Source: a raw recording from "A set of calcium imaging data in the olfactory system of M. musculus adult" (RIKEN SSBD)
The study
In vivo two-photon GCaMP imaging of the adult mouse olfactory system (sensory neuron cell bodies, their axon terminals in glomeruli, mitral/tufted cells), comparing activity during nasal airflow and during odors at several dilutions.

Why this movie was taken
It is the blank (no odor, inferred from the file name) of a concentration series that includes octylamine and 'Pna' (probably phenethylamine). The mouse is living and tracheotomized, with artificial sniffing of one cycle per 0.6 s (inferred). GCaMP3 (brighter when calcium rises) is in mitral/tufted cells, inferred to be dendrites in glomeruli. Both panels show the same 509 x 24 µm strip, 0.66 µm per pixel. Top: gray fluorescence, fixed contrast, lightly smoothed. Bottom: dF/F against the mean of 48-53 s: black no change, red +30%, yellow +80%, white +150% or more, blue -25%, cyan -50%. 207 frames, 0.106 s apart, each the mean of 3 scans, from 48.0 to 69.8 s of a 73 s recording. Stimulus times are not recorded; odor trials in the series have an inferred onset near 55 s. No motion or bleaching correction; detector offset not subtracted; 4 µm blur in dF/F. Only about six frames cover each sniff cycle.

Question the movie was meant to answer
Without odor, does the calcium signal change along the strip during artificial sniffing, and if so where, when and in which direction?

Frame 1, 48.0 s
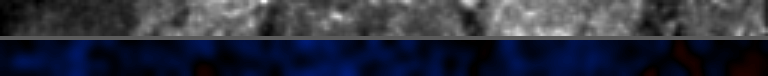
Mitral and tufted cells each send an apical dendrite into a single glomerulus, where its tuft receives glutamate from sensory axons carrying the same odorant receptor. Here their GCaMP3 appears to outline several such tufts in a row: mottled bright neuropil in patches roughly 80-120 µm across, at and above the 78 µm median diameter measured for mouse glomeruli [PMC12686850], separated by dark gaps that are probably periglomerular cell bodies, vessels or unlabelled tissue. The dim end of the strip may hold less indicator or lie partly out of focus, so brightness alone does not rank activity between glomeruli, and the uncorrected detector offset makes its percentage changes look smaller than they are.

In other work, many olfactory sensory neurons respond to airflow itself, partly by mechanosensation [PMC7378796], and this drive, shaped by local inhibition, can make mitral/tufted calcium follow breathing. The tracheotomy separates nasal airflow from lung breathing, so this blank asks whether air drawn through the nose every 0.6 s is enough to modulate the tufts.

At this moment calcium is about 4-8% below its 48-53 s average in most patches and near average in the end glomerulus, beyond the last gap, where a few faint rises appear. No glomerulus is strongly active. The shared dip could be a low phase of the sniff cycle, but slow drift or noise would look the same in one frame.

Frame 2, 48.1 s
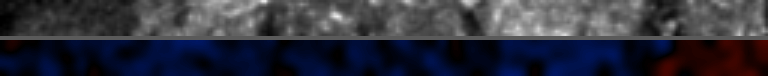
The tufts of one glomerulus, at the far end of the strip beyond the last dark gap, are now taking up calcium together. The faint patches of rise there at 48.0 s have merged within 0.1 s into an increase of about 5% averaged over the glomerulus, reaching about 9% locally, that stops near the gap. Its neighbour across the gap and the other glomeruli stay about 3-6% below their average.

A rise that respects a glomerular border fits shared input: mitral and tufted dendrites in one glomerulus receive the same receptor type's axons and, in other work, are coupled by gap junctions and glutamate spillover, so they tend to depolarize together. Calcium probably enters through glutamate receptors and voltage-gated channels. Airflow-driven sensory input could be the trigger, but so could a spontaneous burst of external tufted cells, and a small local focus shift is not excluded. Recurrence about every 0.6 s would favour sniffing.

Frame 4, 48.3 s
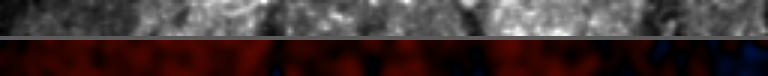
Calcium is now rising in the tufts of most glomeruli while it falls in the end glomerulus that rose first. Within 0.2 s the end glomerulus drops from about 5% above its average to about 1% below it. The middle glomeruli turn positive first, at 48.2 s, and by 48.3 s a weak rise of about 5-7% also fills the dim-end patches and the nearer part of the bright glomerulus beside the last gap.

The glomeruli are thus out of step. In other work, glomeruli lock to different sniff phases, because sensory neurons differ in airflow sensitivity and latency, and periglomerular inhibition reshapes their input. Such differences could explain this order without a wave spreading between neighbours: the middle leads the later group, and the early glomerulus lies at one end. The earlier shared dip now looks more like a trough than slow drift. GCaMP3 transients decay over about 0.2 s in cardiac cells [PMC4630588], so the indicator can follow a small rise and fall of this speed, though blunted; repeats are needed to tie it to the sniff.

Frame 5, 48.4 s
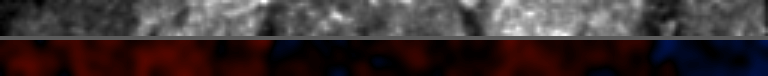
Calcium is now falling in the middle glomeruli while the dim-end tufts and the bright glomerulus beside the last gap stay about 4-6% above average. The end glomerulus, first to rise at 48.1 s, sinks further, to about 3% below average across its whole width, with its edge still at the gap. It has gone from high to low in about 0.3 s, half a sniff cycle, which fits airflow locking but is not yet one full period.

The middle tufts thus rose early and are fading early, while the dim end follows later. Probably each glomerulus turns on and off with its own sensory input and periglomerular inhibition, rather than passing activity to its neighbour. Its mix of dendrites could matter too, since in other work tufted and mitral cells prefer different sniff phases without odor [PMC7378796].

Sideways tissue movement is a weak rival here: the bright body in the dark gap beside the bright glomerulus keeps its place and brightness, and the neuropil shifts by no more than about 0.2 µm, when even a 1 µm shift would change a glomerulus's average by only 0-2%. Movement in depth cannot be measured from this single plane.

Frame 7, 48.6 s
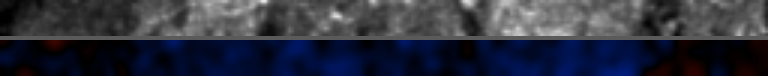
Most glomeruli have now switched to a low-calcium phase together, while the end glomerulus begins to recover. The patch beside the first gap and the bright glomerulus go from about 5% above average to 5-9% below it within 0.2 s. The middle falls first, the bright glomerulus beside the last gap follows, and the dim end stays positive longest, only reaching about average at 48.6 s. The end glomerulus returns from its dip to about average, with patchy, faint rises.

This resembles the pattern at 48.0 s, one 0.6 s sniff earlier, so it is the first hint of a full cycle. If sniffing drives it, sensory input is probably waning in most glomeruli, with the tufts clearing calcium and periglomerular inhibition perhaps helping, while the end glomerulus runs at a different phase.

The structures in the gaps and the fine neuropil stay in place through the fall, so sideways displacement does not account for it; a small focus change within each cycle is not excluded.

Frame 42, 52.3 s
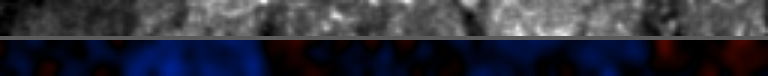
The tufts are still cycling every 0.6 s, some six sniffs later, with swings of about 4-9% around the average and no overall build-up; only the patch beside the first gap has begun to sit slightly low. Most tufts are low at 51.6-51.7 s, high at 51.9 s and low again by 52.2 s, while the end glomerulus does nearly the opposite, dipping at 52.0 s and recovering by 52.2-52.3 s. This repeat makes drift or a single spontaneous burst unlikely and favours a rhythm tied to the sniff cycle.

The middle tufts again fall and recover early, already near average at 52.3 s, when the patch between the dim end and the first gap is at its lowest, about 10% below. Averaged over the cycles so far, the order is steady even though single sniffs vary: the end glomerulus peaks about 0.17 s before the middle, the dim end about 0.04 s after it, and the bright glomerulus and that patch about 0.06 s after it. Glomerulus-specific airflow drive and inhibition could set these phases, and I see no wave passing along the strip: neighbours across the last gap are the furthest apart in time. The opposite phases rule out a uniform brightness change, and the measured sideways shift is too small to produce the swings.

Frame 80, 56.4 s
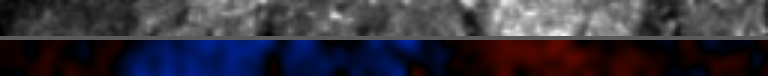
The glomeruli no longer swing around a shared average: they step apart in calcium level at about 55.3 s. The tufts of the bright glomerulus and of the dim end jump together at 55.4-55.5 s, the bright one to about +18% in its brighter half and the dim end to about +12%, after a smaller dim-end rise at 54.9 s. The patch between the dim end and the first gap, already sagging, drops at the same time and stays 4-14% below average. The bright glomerulus dips to slightly below average at 55.8 s, climbs to about +15 to +20% at 56.1 s, above its earlier peaks, and is still 4-8% up at 56.4 s, when the dim end has returned near average. The middle still rises and falls early, and the end glomerulus shows no step and stays roughly out of phase with the bright one.

The bright glomerulus brightens across its width with its fine structures in place, which favours calcium entry over sideways movement, though not over focus change. Probably its sensory drive has strengthened, while less excitation or lateral inhibition lowers the neighbours. A blank-valve switch near 55 s is a likely trigger, because odor responses of the same strip begin at the same time in other trials; it could alter airflow or carry trace odor. Chance spontaneous change remains possible.

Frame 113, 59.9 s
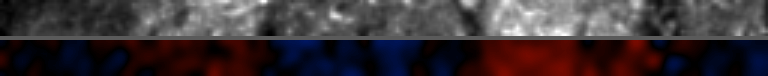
The bright glomerulus now holds raised calcium, with the sniff rhythm riding on top. Its troughs still touch average at 57.0 and 57.6 s, but from 58 s on even they stay above it: the tufts reach about +20-25% at 59.1-59.2 s, sink to about +5-7% at 59.4 s, then climb again to about +15% by 59.6-59.7 s. This elevation reaches both sides of the glomerulus, stronger on its brighter side, and stops at its borders. Probably its tufts receive stronger excitation each sniff, and calcium or GCaMP3 does not fully recover between cycles; unequal peaks suggest drive varies from sniff to sniff. One such sniff, at 58.5 s, gives the dim end and the middle their largest rises of this interval too, about 10%, so part of the variation is shared, as a stronger sniff or a common modulatory input would produce.

The patch beside the first gap has recovered from its low state by 57 s: it cycles between about -5% and +10%, so whatever lowered it was not lasting. The middle still falls early, and the end glomerulus stays out of phase with weak swings. Fine structures remain in place and sideways shifts are far too small to explain the sustained rise; a focus change could contribute but would have to affect this glomerulus and spare the neighbour across the gap.

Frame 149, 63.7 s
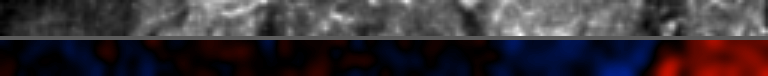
Raised calcium passes out of the bright glomerulus and appears in others, in steps. The bright glomerulus loses its elevation by 61.7 s. At 62.0-62.1 s the patch beside the first gap and the middle jump together, to about +18% and +10%, and they stay raised through the next sniffs. The end glomerulus follows at 63.0 s: its tufts reach about +15%, fall to +2% at 63.5 s and climb back to +15% by 63.7 s, so its old rhythm continues, larger and on a higher level. By then the bright glomerulus, after a peak of about +7-8% at 63.3-63.4 s, is 5-8% below average. The middle still leads the patch slightly, and the end glomerulus keeps its nearly opposite phase.

The 62 s jump comes when odor responses end in other trials of this strip, and the middle rises at the same moment in those trials too. A valve switching back, with its change in flow, could therefore release these glomeruli, perhaps through sensory drive or rebound from inhibition. The end glomerulus rises a second later, so it needs another cause, such as slower modulation, lateral inhibition lifted by its neighbour, or focus drift. A small bright structure in the gap between them brightens with it and follows its sniff rhythm, so it is probably a process of the end glomerulus rather than separate tissue coming into focus.

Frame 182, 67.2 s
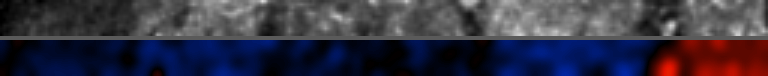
The sniff rhythm continues with unchanged timing, but the bright glomerulus and the patch beside the first gap now cycle from a lower calcium level. The patch lost its raised state by about 64.7 s. The tufts of both dip about 12-15% below average at 66.6 s and climb only to near average by 66.8-66.9 s. The middle again leads, turning positive at 66.7 s and peaking near +7% at 66.8 s. The end glomerulus keeps its nearly opposite phase and has stayed at or above average, from about +4% at 66.9 s to +15% at 67.2 s.

This stable order, with the middle ahead of the patch and bright glomerulus and the end opposed to them, fits glomerulus-specific airflow drive and inhibition better than a travelling wave. The slow levels are less trustworthy: the small structure in the last gap stays bright all cycle, and a spot in the middle stays below average while its surroundings rise. The tissue has crept sideways by about half a micrometre since the start, enough for such a local offset but not for a change across a whole glomerulus; focus drift is not measured, so lateral inhibition between the two neighbours remains a guess. Bleaching cannot raise the end glomerulus, and the dim end and middle have not faded.

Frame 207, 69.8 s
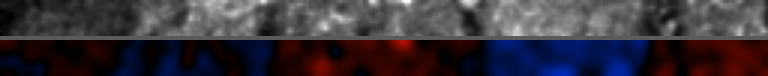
The sniff rhythm persists to the end of the movie, but the tufts of the bright glomerulus now stay below their 48-53 s average throughout the cycle. In the last sniff they come closest at 69.3 s, sink to about 15-20% below at 69.6-69.7 s, and begin to recover at 69.8 s. The middle turns positive in places by 69.7 s and across most of its width by 69.8 s, with the dim end close behind, so the middle still leads them. The end glomerulus, still nearly opposed, is weakest at 69.4 s and peaks near +12% at 69.6-69.7 s.

About 36 sniffs without odor therefore show a repeating, glomerulus-specific sequence and no travelling wave, as expected if nasal airflow drives each glomerulus with its own delay and inhibition. The fall of the bright glomerulus is not general bleaching, because the middle and dim end still cycle around average. The small structure in the last gap has dimmed by about half since 67.2 s while the end glomerulus keeps almost the same level, so a shared focus change does not simply explain both. Sideways movement is too small to make the rhythm; a sniff-locked change of focus is not excluded, so the rhythm is very probably, but not certainly, neural calcium.

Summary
Mitral and tufted cells send dendritic tufts into glomeruli, where sensory axons excite them and periglomerular cells inhibit them. In other work, patterned airflow alone drives sensory axons in about half of glomeruli [PMC13116878], so sniffing can pace this circuit. Here the GCaMP3 signal rose and fell every 0.60 s from 48.0 to 69.8 s, by about 4-8% either side of its local level. The order was stable: the end glomerulus peaked about 0.18 s before the middle, the dim end about 0.03 s after the middle, and the bright glomerulus and the patch beside the first gap about 0.05-0.06 s after it. Each glomerulus probably follows its own airflow drive and inhibition.

Slower changes lay on top. At about 55.3 s the bright glomerulus and dim end stepped up while the patch fell; the bright one peaked near +20-25% at 59.1 s and lost its elevation by about 61.7 s. At 62.0 s the patch and middle jumped, and at 63.0 s the end glomerulus rose and stayed raised. The bright glomerulus spent most of each cycle below average after about 64 s.

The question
Answered for the signal, partly for its cause. Without odor, calcium signal changes along the whole labelled strip at the sniff period, in every glomerulus and throughout the movie. The opposed phases show at 48.4 s, when the dim end and bright glomerulus are high and the end glomerulus is low, and at 51.6-52.3 s, where the pattern repeats.

There is no direction of travel: each glomerulus rises and falls as a unit, delays jump at the borders, and the two neighbours across the last gap are about 0.23 s apart. Faster spread within a glomerulus would be missed at six frames per cycle. Sideways motion does not explain the rhythm: shifts are about 0.2 µm, and even 1 µm would change a glomerulus by only 0-2%. The order recurs before odor in the two phenethylamine trials examined. In the octylamine 1:100 trial the rhythm is almost absent before odor in the middle and bright glomeruli yet normal in the patch, which whole-tissue movement could not do. Motion in depth is unmeasured and no airflow trace is given, so airflow as the driver is well supported but not proven.

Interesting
1. The largest slow steps fall at the times odor begins and ends in other trials, about 55.3 and 62 s, and the middle rises near 62 s in those trials too. The blank valve may therefore change airflow. Residual odor of this series is less likely, because the end glomerulus, the strongest responder to the octylamine 1:100 and phenethylamine stimuli, does not step up at 55 s. Confidence is moderate, since this is one blank and valve times are inferred. Repeated blanks with and without valve switching, recording flow, would test this.

2. The two glomeruli flanking the last gap oscillate nearly in opposition in every part of the movie. This could reflect sensory latency, lateral inhibition, or a different mix of tufted and mitral dendrites, which prefer different sniff phases in other work [PMC7378796]. The phase relation is well supported, its cause is not. Imaging their sensory terminals, then blocking GABA receptors locally, would help separate these.

3. The bright glomerulus falls below its starting level after its raised period, reaching about 15-20% below at 69.6-69.7 s. General bleaching is unlikely, because the middle and dim end do not fade. Adaptation, lasting inhibition or local focus drift remain; a calcium-insensitive reference fluorophore would tell.

